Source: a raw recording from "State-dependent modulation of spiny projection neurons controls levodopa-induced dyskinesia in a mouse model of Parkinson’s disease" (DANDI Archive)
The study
The authors compare striatal slices from unlesioned mice, mice with a one-sided 6-OHDA lesion of dopamine neurons, and lesioned mice made dyskinetic with repeated levodopa. This part asks how these states affect acetylcholine release and its control by dopamine D2 receptors.

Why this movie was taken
It is one of many recordings made to compare states and bath drugs, not chosen for its content. The slice is from a male wild-type C57BL/6J mouse, lesioned and levodopa-treated, 24-48 h after the last dose (off-state). Two-photon imaging of dorsolateral striatum shows GRAB-ACh3.0, which brightens with extracellular acetylcholine. Four columns are separate trials at one site, aligned on the stimulus: no drug, 50 nM dopamine, 10 µM quinpirole (D2 agonist), 10 µM sulpiride (D2 antagonist); columns 2-4 were filmed 7, 22 and 32 min after column 1, washout not stated. Top: smoothed fluorescence. Bottom: dF/F from pre-stimulus baseline, -10% (black) to +53% (white), more heavily smoothed. Twenty pulses at 20 Hz run from 2.9 to 3.9 s; the electrode is about 200 µm away, out of view. 47 frames, 0-9.183 s, each scanned line by line over 0.2 s; 0.173 µm per original pixel, enlarged 2.25-fold. Fields can shift between trials; motion, bleaching and detector background are uncorrected.

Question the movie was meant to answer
Does sensor fluorescence change around the burst, when and where in the field, and does this differ between bath conditions?

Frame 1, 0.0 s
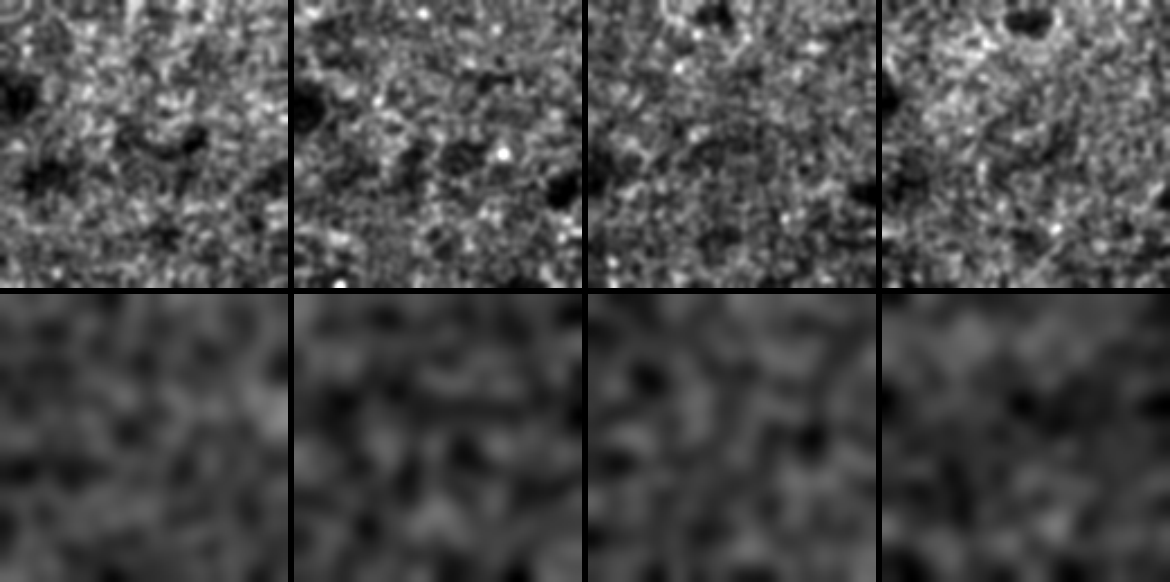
Cholinergic interneurons are sparse in the striatum, but their dense axons supply most of its acetylcholine. They fire spontaneously, vesicles release the transmitter, and acetylcholinesterase clears it quickly. D2 receptors on these neurons, coupled to Gi/o, normally let dopamine restrain both firing and release, partly by reducing calcium entry. In this slice the lesion has removed much of the dopamine input and levodopa was last given a day or two ago, so endogenous D2 drive is probably low. The burst will test how much acetylcholine the axons can release, dopamine and quinpirole whether D2 receptors can still curb it, and sulpiride whether any D2 restraint remains to be lifted.

The field is only about 22 µm wide, so it samples neuropil. The sensor sits in fine, grainy membrane, and the gaps a few micrometres across are probably unlabelled processes or small vessels. The field shifts by about 1-2.6 µm between trials, so many gaps can still be matched, least surely in quinpirole.

Now, 2.9 s before stimulation, the sensor reads 3-6% above each trial's pre-stimulus mean across the whole field, in all four conditions. An offset shared by every bath suggests sensor not yet bleached by the scan rather than extra acetylcholine, and the weak patches are best explained by noise. Because each trial is normalised to its own baseline, this does not show that resting acetylcholine is equal across drugs.

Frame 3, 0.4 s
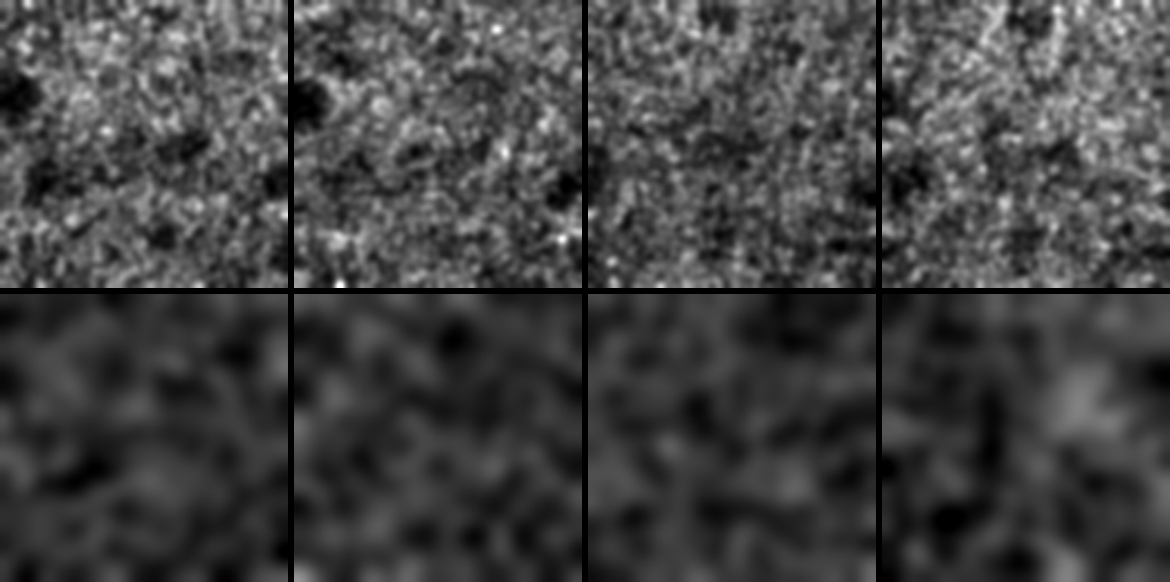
Cholinergic axons still show no coordinated release in any condition, 2.5 s before the burst. Without drug, in dopamine and in quinpirole, the faint dF/F patches rearrange from frame to frame. The sensor has dimmed by about 2-4 points across the field in those three trials, which bleaching could explain as easily as falling acetylcholine.

In sulpiride, one patch of neuropil about 2 µm across now reads some 18 points above its surroundings, but it was not there 0.2 s earlier. Spontaneous release from a nearby varicosity is conceivable, since cholinergic interneurons can fire on their own in slices and D2 block would remove any remaining restraint. A single frame cannot separate that from noise, and the darker areas beside the patch fit noise. In another dyskinetic slice given one pulse, GRAB-ACh3.0 still kept over a third of its response 0.2 s later, so a real puff this strong should leave a weaker remnant in the next frame.

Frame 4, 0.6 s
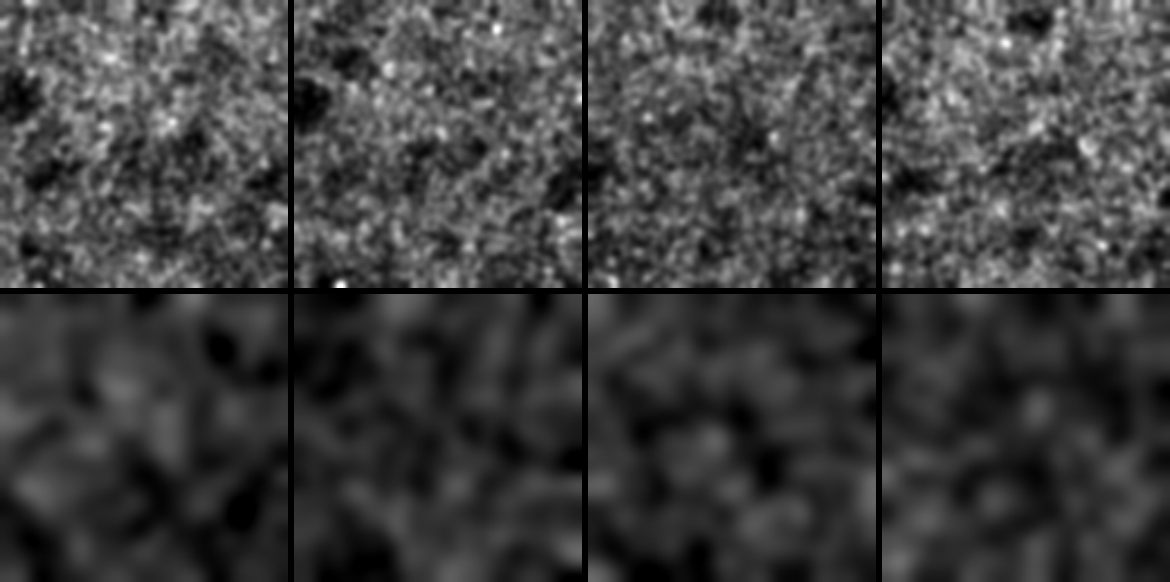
The sulpiride slice gives no support for spontaneous acetylcholine release: the patch of neuropil that read high 0.2 s ago has fallen to slightly below its surroundings. Acetylcholinesterase could clear a small puff that fast, but the sensor should still hold roughly a third of a real signal after one frame, so a transient ought to have left a faint remnant in the same place. Only a smaller, fainter spot lies a couple of micrometres away, no stronger than patches elsewhere, and the darker areas beside the old patch have rearranged too. The unlabelled gaps have not moved, so noise explains the patch better than tissue movement or a varicosity freed from D2 restraint.

Without drug, weak patches read slightly higher across one side of the field, while dopamine and quinpirole show similar scattered flicker; none is yet sustained. The sensor has also dimmed a little further in every trial, as continued early bleaching would do. Interneurons may still be firing tonically, since steady acetylcholine would be absorbed into each trial's baseline.

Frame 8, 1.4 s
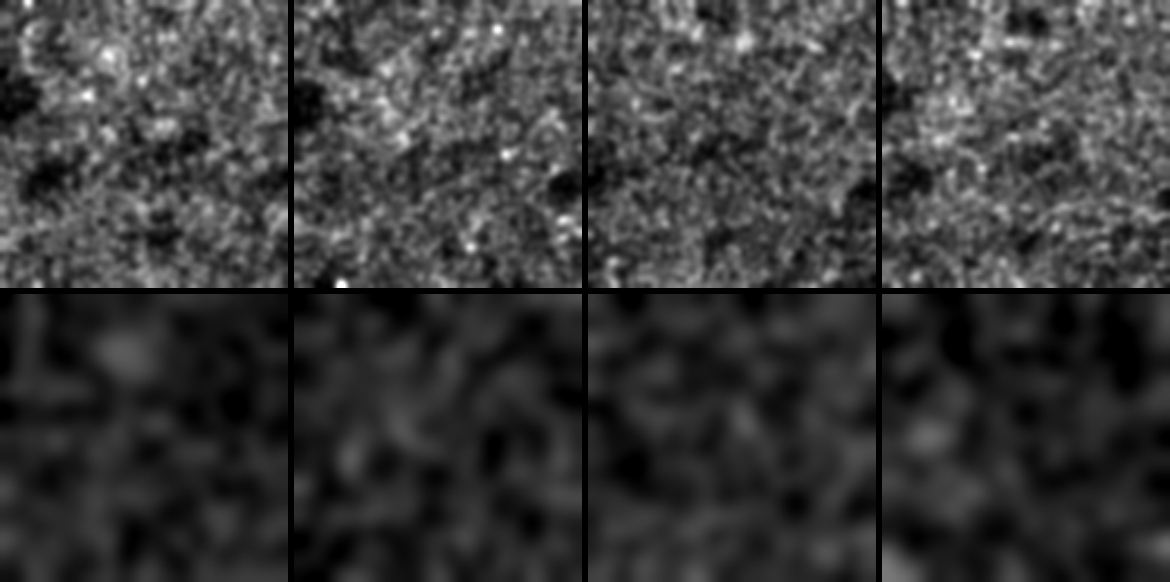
Cholinergic axons still show no release event in any condition, now 1.5 s before the burst. The field-wide dimming since the start, 5-8 points in all four trials, has largely levelled off; being common to every bath, it probably reflects early bleaching. Without drug, the higher reading across one side of the field was gone 0.2 s later, so it was flicker rather than a build-up of acetylcholine. New patches a micrometre or two across now stand out without drug and in sulpiride, but neither was clearly present in the same place one frame earlier, and similar ones have come and gone throughout. The unlabelled gaps hold their places within each trial, so the tissue has not moved much and photon noise probably drives most of this rearrangement.

This quiet does not mean silent interneurons. In slices from dyskinetic mice off levodopa they fire about three times a second (PMC12187130), and each 0.2 s frame blends many unsynchronised axons into a steady level. Sulpiride therefore reveals no visible bursts of spontaneous release, but its effect on tonic acetylcholine remains untested.

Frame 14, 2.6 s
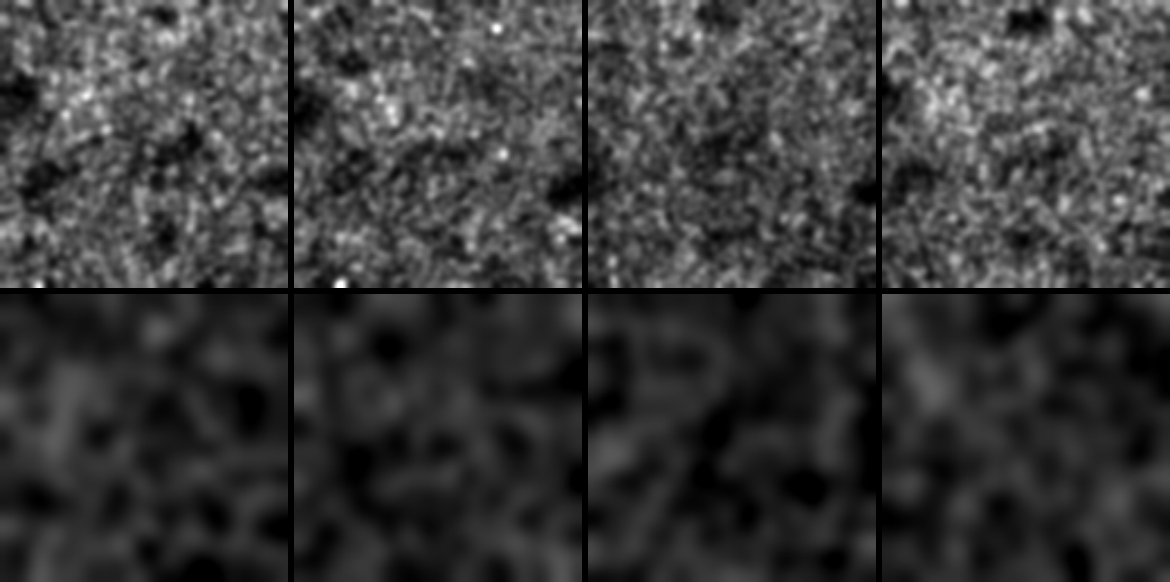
Cholinergic axons stay without visible coordinated release through the last second or so before the burst, in all four conditions. In sulpiride, a faint patch of neuropil near the middle of the field reads slightly high in roughly the same place at 2.0 and 2.2 s, the nearest thing so far to a lasting transient. It is lost among its surroundings by 2.4 s, and the patch now standing out lies several micrometres away. Patches of similar strength come and go without drug and in the two agonist trials, so chance overlap of noise is likelier than release from one varicosity, though a very small puff cannot be excluded.

The field as a whole drifts little: quinpirole slides by about two points and sulpiride recovers by about as much, while the other two barely change. Acetylcholine supply and breakdown probably stay in rough balance. That gives the burst a fairly flat baseline: evoked release should rise together across the neuropil, unlike this flicker.

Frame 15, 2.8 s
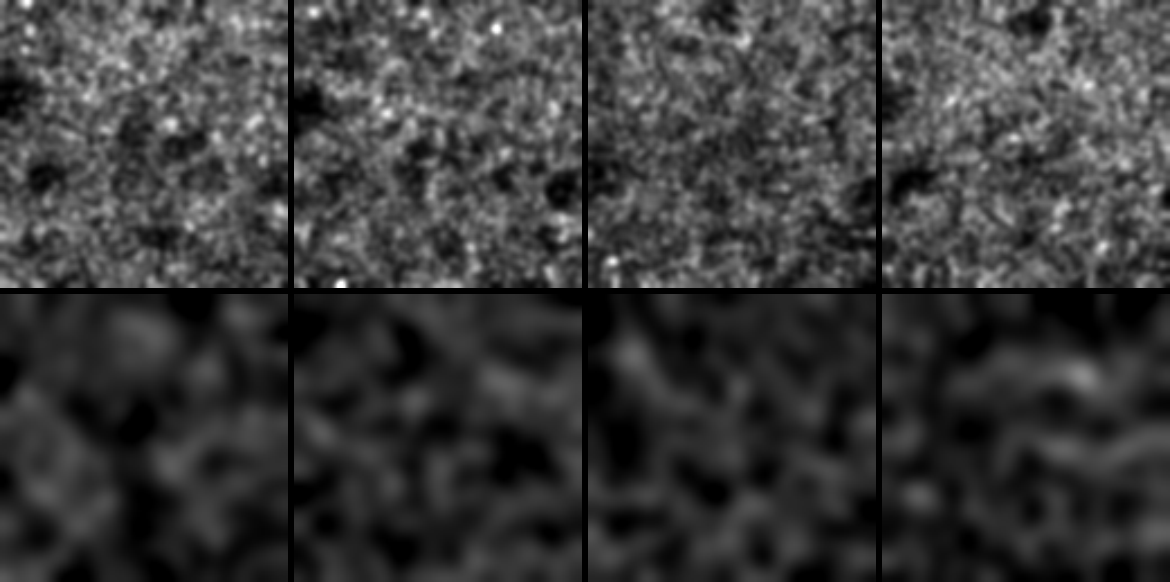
Cholinergic axons show no evoked release yet in any condition: the sensor stays at its pre-burst level over the whole field. The first pulse comes at 2.9 s, so if this label marks the middle of the 0.2 s scan, the frame ends just as the burst begins. The tissue on the side scanned last would then have had at most a few milliseconds to respond, and it reads no more than 2-3 points above its earlier level in any trial. This frame therefore says nothing about how much the first pulses release.

In sulpiride, two streaks of neuropil read higher than 0.2 s ago. They are among the strongest of the quiet period, but they cut across the scan lines and so were read over many lines rather than at one moment, and the unlabelled gaps have not moved. Noise is the likeliest explanation, though spontaneous release remains possible. The earlier sulpiride patch has faded, again arguing against a lasting transient there.

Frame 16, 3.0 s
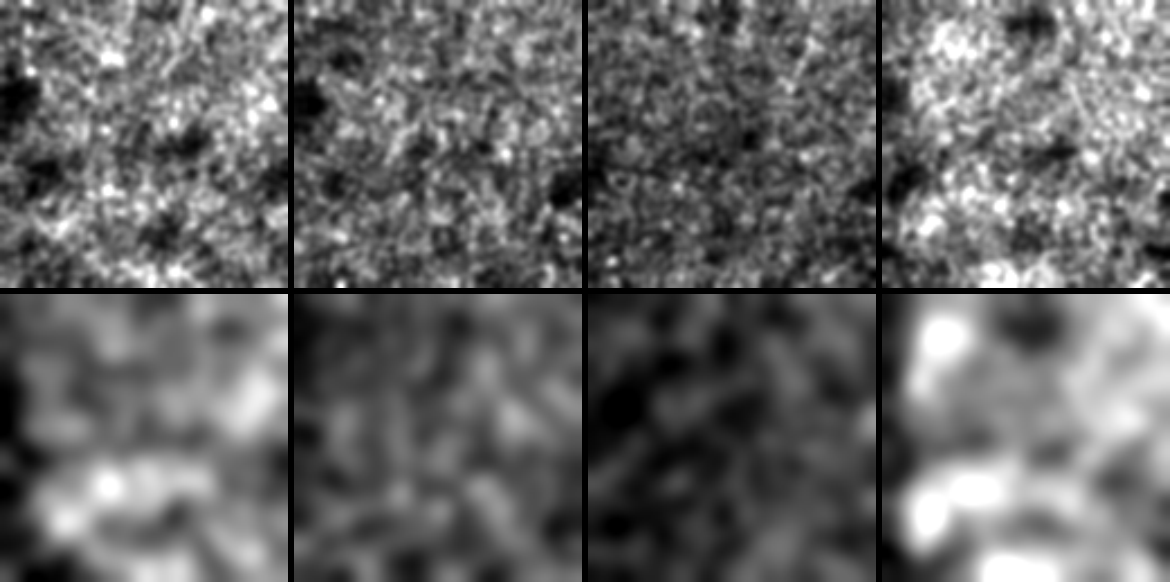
Cholinergic axons have now released acetylcholine in response to the first few pulses. The scan sweeps across the field over 0.2 s, so it also records the order of events. The edge scanned first is still at baseline in every trial, because it was read before the axons responded. Beyond it, sensor fluorescence climbs within about 50 ms to a plateau near 24 points without drug, 32 in sulpiride and 11 in 50 nM dopamine, so the first pulse or two already give most of the signal. Quinpirole stays near baseline through about half the scan and reaches some 9 points only in the last third, after about three pulses. That delay fits a low initial release probability, probably through Gβγ inhibition of presynaptic calcium channels by D2 receptors that still work after lesion and levodopa.

The larger sulpiride response hints that some D2 restraint remained, from residual dopamine or basal receptor activity. Its strength in the last trial argues against simple rundown explaining the weak agonist responses, but single sequential trials cannot exclude drift.

Release looks uneven: a lower band and the bottom edge are strong in both the undrugged and sulpiride trials, while the unlabelled gaps brighten less. That agreement suggests clustered varicosities or sensor-rich membrane.

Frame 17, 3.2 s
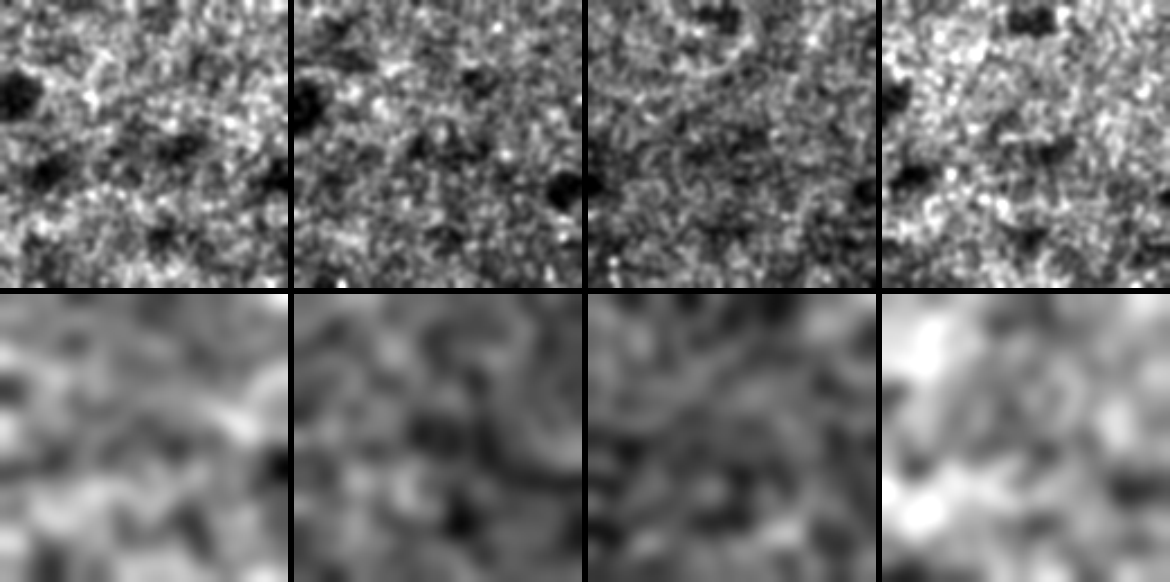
Cholinergic axons in quinpirole now respond across the whole neuropil, rising from about 4 to 13 points and reaching the level of the dopamine trial, which climbs only from 11 to 14. D2 activation therefore weakens release here without abolishing it. Quinpirole had already begun to rise in the part of the field scanned late in the last frame, so its delay looks real: inhibited terminals probably need several pulses to build up enough calcium.

Without drug and in sulpiride, what seems like a further rise is mostly the first-scanned edge filling in; elsewhere the undrugged sensor stays near 24 points and sulpiride slips slightly, although the burst continues. The first pulses probably released most of the acetylcholine, with vesicle depletion, muscarinic autoinhibition and acetylcholinesterase offsetting later release; these trials cannot separate those causes. Autoinhibition may be the weaker candidate, since M4 autoreceptors on these neurons are reduced after dopamine lesion (PMC11578179). Sulpiride remains strongest. Its upper and lower patches along one side persist, supporting locally strong release or sensor response, whereas the bottom-edge patch fades.

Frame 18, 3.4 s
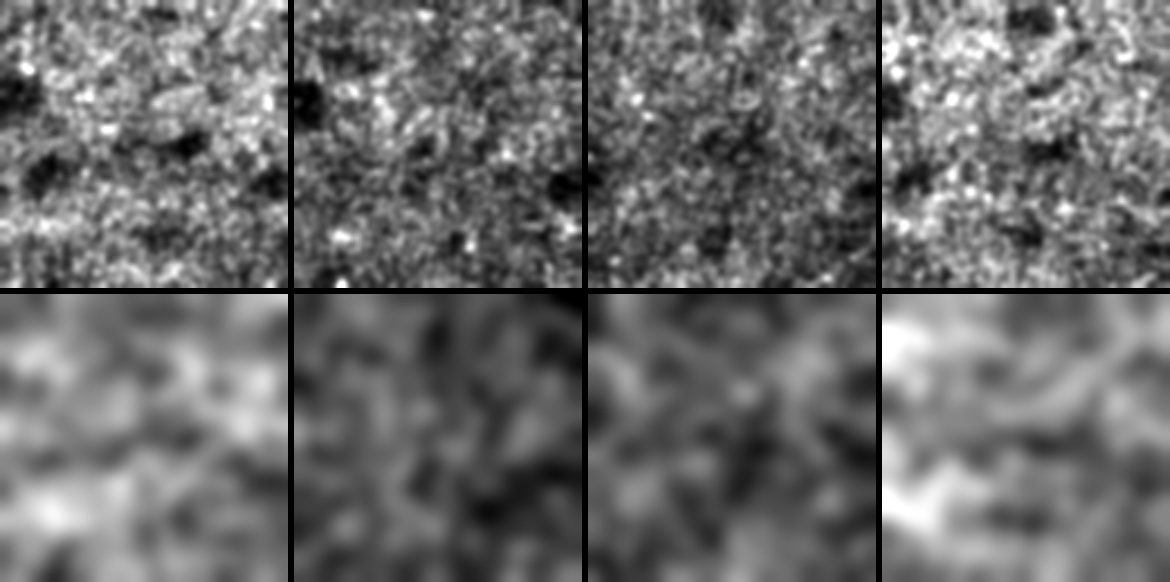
Cholinergic axons without drug hold acetylcholine at a plateau midway through the burst, after about ten pulses, while those in sulpiride have begun to lose it. The undrugged sensor stays near 25 points above its pre-burst level and sulpiride falls from about 30 to 26, so their gap has all but closed. That makes D2 block look like a stronger early response rather than a steadily larger one, and weakens the case for much residual D2 restraint. Greater early release could leave fewer vesicles or more muscarinic autoinhibition.

Dopamine and quinpirole remain well below both. Dopamine dims from about 14 to 10 points and quinpirole holds at 13, so their order is not reliable, but the restraint by D2 agonists now spans several frames.

In sulpiride, the two strong patches persist along one side, and the lower one matches a patch in the undrugged trial once their small offset is allowed for. That favours a fixed local feature, either clustered varicosities or membrane where abundant sensor outweighs detector background.

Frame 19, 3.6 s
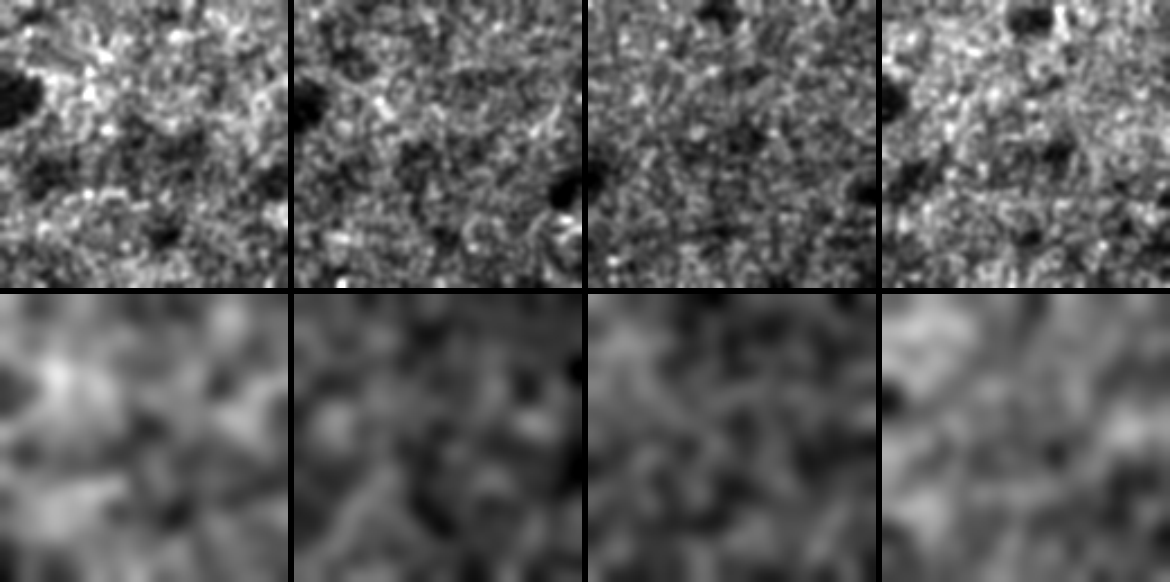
Cholinergic axons now seem to be losing the ability to hold acetylcholine up, although pulses are still arriving. The sensor dims across most of the neuropil in every condition, by about a quarter without drug, a fifth in dopamine and almost a third in quinpirole and sulpiride. After a single pulse in another dyskinetic slice the sensor lost over half its signal in 0.2 s, so it can follow a fall of this speed. Release per pulse is probably lagging behind acetylcholinesterase, through vesicle depletion, muscarinic autoinhibition or failing axon excitation. What looked like a plateau at 3.4 s now looks more like a broad early peak.

Sulpiride falls furthest in absolute terms and ends level with, or just below, the undrugged trial. In proportion, however, quinpirole's much smaller response fades as fast. That argues against simple exhaustion by the amount released and favours a cause shared by all trials. D2 block here still changes the early response more than the late one, and both unrestrained trials exceed the agonist trials.

The two strong sulpiride patches weaken with their surroundings, the lower one most.

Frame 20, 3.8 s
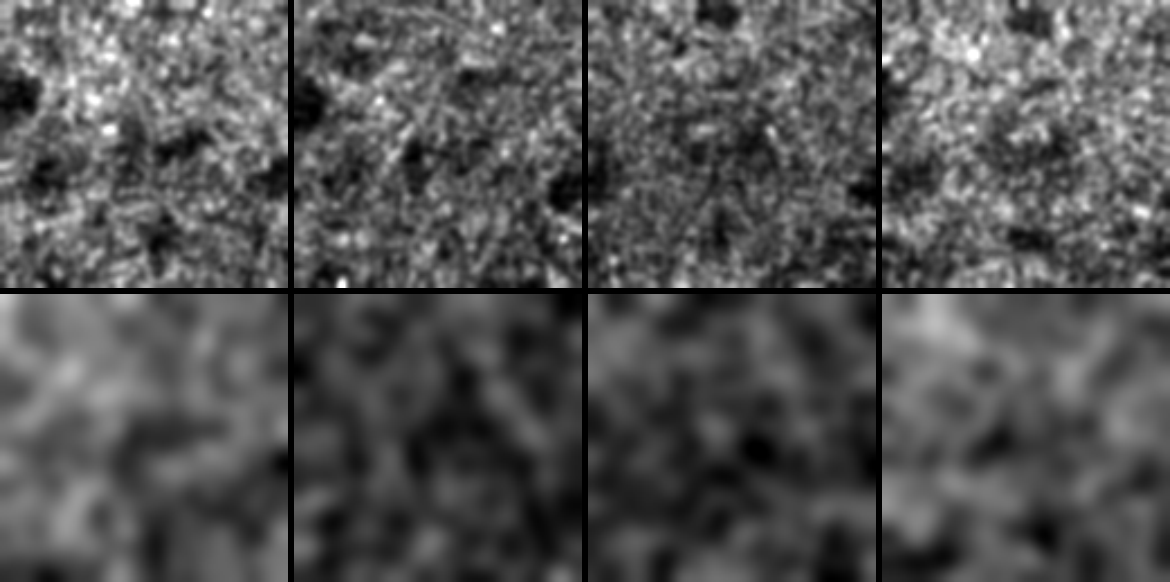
Cholinergic axons are losing ground to acetylcholine clearance as the burst ends: the sensor dims by about 4 points across the neuropil in all four conditions. That is roughly a quarter of what remained without drug and in sulpiride, but two fifths in quinpirole and half in dopamine. The last pulses fall within or at the end of this scan, and the decline began before then, which supports falling release per pulse rather than clearance after stimulation alone. The side scanned later is already dimmer without drug and in sulpiride, as expected if acetylcholine is falling while the frame is read.

In dopamine, fluorescence is now not far above baseline over much of the field, and the discrete patches seen 0.2 s ago are gone, so they were probably noise. Quinpirole is similarly low. The undrugged and sulpiride trials remain clearly higher and nearly equal, which fits restraint by D2 agonists but little effect of D2 block late in the burst.

In both of those trials the upper neuropil holds more signal than the lower, so the fade may differ regionally. Sulpiride's upper patch along one side remains the brightest and the lower one is weaker.

